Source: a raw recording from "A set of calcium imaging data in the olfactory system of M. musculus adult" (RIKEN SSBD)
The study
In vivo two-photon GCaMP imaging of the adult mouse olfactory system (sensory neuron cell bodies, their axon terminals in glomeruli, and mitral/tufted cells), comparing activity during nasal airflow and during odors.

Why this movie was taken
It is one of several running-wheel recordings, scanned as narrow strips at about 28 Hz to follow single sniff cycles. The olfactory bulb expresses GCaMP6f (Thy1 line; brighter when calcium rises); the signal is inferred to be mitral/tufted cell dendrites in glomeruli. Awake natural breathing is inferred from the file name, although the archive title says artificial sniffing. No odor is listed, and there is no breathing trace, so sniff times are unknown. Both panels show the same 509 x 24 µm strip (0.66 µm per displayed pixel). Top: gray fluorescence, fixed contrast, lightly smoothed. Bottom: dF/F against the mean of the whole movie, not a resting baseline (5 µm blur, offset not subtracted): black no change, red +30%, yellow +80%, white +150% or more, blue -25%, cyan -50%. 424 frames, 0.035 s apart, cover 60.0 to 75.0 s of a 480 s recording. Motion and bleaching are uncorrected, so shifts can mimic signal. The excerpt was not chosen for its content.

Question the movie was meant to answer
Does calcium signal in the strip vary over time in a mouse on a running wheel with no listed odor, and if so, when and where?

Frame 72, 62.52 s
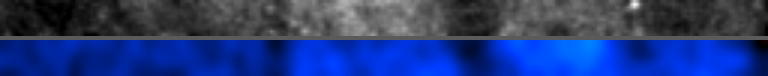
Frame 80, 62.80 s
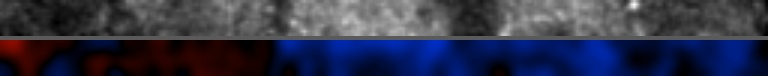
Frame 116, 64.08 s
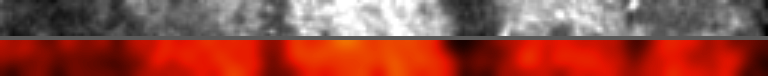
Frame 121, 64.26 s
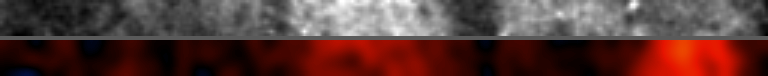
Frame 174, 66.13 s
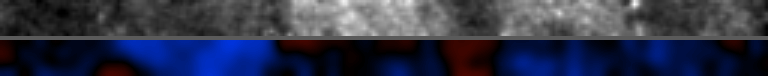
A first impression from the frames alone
One glomerulus-sized territory joins a shared round late and stays active while its neighbour switches off. Seen: in the strongest shared rise the end territory is still near the movie mean when the others climb. It crosses half its peak 0.1-0.2 s late and holds near 30% (core near 40%) at 64.15-64.26 s, while the smaller bright territory beside it falls to the mean across a sharp border. Known: all tufts in this line carry the same indicator, so slow GCaMP6f decay should not give a late onset plus a plateau in one territory only. Inference: the whole response is shifted in time, which suggests receptor-specific late sensory drive (for example a different inhalation phase or airflow zone) or delayed release from inhibition between glomeruli. The delay is not fixed, because this territory leads at 73.62 and 74.45 s, so a purely anatomical lag is unlikely.

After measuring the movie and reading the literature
A glomerulus gains strength later in a sniff-like burst
In an awake mouse with no listed odor, one patch of olfactory bulb looked late in a single burst because its share of a few rapid, probably sniff-driven pulses was weighted toward the later ones, while most of its pulses (62 of 74 over 15 seconds) came within one video frame of a pulse in its neighbor.

Three tests that the explanation needs cannot be run here: alignment to breathing, imaging of the sensory input, and the remaining 465 s of the recording. What follows is about one burst in one movie, plus counts over 15 s.

The picture the first reader described is real. Near 64 s the end patch sits at +3.5% while its bright neighbor is already at +21%; about 0.35 s later the end patch is at +50% and the neighbor at +10%. The border is sharp, image shifts are at most a quarter of a native pixel, and the end patch is not saturated. The uncorrected, lightly smoothed display did not create the switch. The movie-mean reference did exaggerate the lateness: the end patch started 21% below its mean, so a 23-point rise only brought it to zero.

A delayed response is not the best reading. The rise is a train of pulses about 0.12-0.15 s apart, probably fast sniffs. The end patch pulses at 63.83, 63.96, 64.08 and 64.24 s, its neighbor at 63.85 and 64.08 s. Its rises grow and it adds a weaker fourth pulse, which gives the late half-rise and the plateau. Detecting pulses independently, 62 of 74 end-patch pulses fall within one frame of a neighbor pulse, against 26 expected by chance, and the fast-band lag is -7 ms. Pulse-strength differences repeat across image rows (r 0.84).

Several measurements go the other way. Inside the burst, the raw traces match best with the end patch about 0.1-0.14 s late, and a delay of one full cycle would also line up the pulses. Slow signals lag by 18 ms over the movie. Twelve of 74 pulses have no close partner. The first end-patch pulse is of ordinary size. Over nine shared rises, the end patch is clearly late in three and early in two, and only this event is late on both measures. I therefore give reweighting about 75% and a delay about 15%.

Similar switches occur in two of three other movies, without a chance control. Coincident neighbor pulses exceed chance in eight of ten pairs there, nine with a fixed offset.

The cause is open: sensory drive, local facilitation or inhibition between glomeruli would all fit. Glomerulus-specific changes across successive inhalations are published for odors, awake mice included (PMC8059884), and small odorless sniff responses are known (PMC3610170). What is left is an odorless single-burst example. The probable source paper could not be opened.

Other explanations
1. Whole response of E delayed by 0.1-0.2 s in this burst (first reader; receptor-specific late drive): about 15%. For: best raw lag 0.1-0.14 s inside the event. Against: E pulses with D at 63.83 s; over 9 shared rises E's half-rise lag varies in sign; fast-band lag is -7 ms.
2. Motion, focus or display artefact as the whole cause: about 3%. Small shifts and a stable border spot. E's relative contrast dips at frame 120 (0.145 vs mean 0.20), which brightening alone may produce.
3. Slow indicator decay in E only: about 2%. E falls from 57% to -5% in about 0.17 s after the plateau.
4. Unrelated private activity in E that happened to overlap the burst: about 5%.
Causes of reweighting, not separable here: sniff-to-sniff changes in sensory drive (airflow, ambient or own odor), facilitation within the glomerulus, or inhibition between glomeruli and its release. The first reader's release-from-inhibition idea therefore remains possible but untested.

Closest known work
Nearest: PMC8059884 (opened). Same: glomeruli show distinct facilitating, adapting and suppressive patterns across successive inhalations, in awake mice too, with M/T calcium matching glutamate input; spontaneous transients without odor are shown. Differs: odor-evoked, averaged, breathing recorded, mostly 3-6 Hz. Left as new: only a single-burst example with no listed odor.
PMC3610170 (opened). Same: awake M/T calcium, and each sniff gives a small response in all glomeruli without odor. Differs: shared fluctuations, odor responses.
PMC7378796 (opened). Same: sniff-locked glomeruli in awake mice, with different preferred phases. Differs: averages over sniffs, sensory axon terminals for the glomerular data.
PMC13116878 (opened). Same: glomerulus-specific basal activity in awake mice, partly airflow-driven. Differs: stable map, slow sampling.
PMC6397952 (abstract only). M/T cells sensitive to odor change between consecutive inhalations.
Iwata 2017: could not be opened.

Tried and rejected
- Motion or focus and saturation in E: did not account for the event.
- Constant E-D lag: near zero on fast signals, though 18 ms on slow ones.
- Uniqueness: comparable sustained residuals elsewhere; the switch detector fires in 2 of 3 other movies.
- Pulses defined from the summed trace bias toward coincidence and only 30 of 76 were clear in all four territories; replaced as main evidence by independent detection with a circular-shift null.
- Local-baseline half-fall for E: invalid because the trace re-crossed the threshold on a sub-pulse; not used.
- First registration attempt in a check failed and was redone in a check.

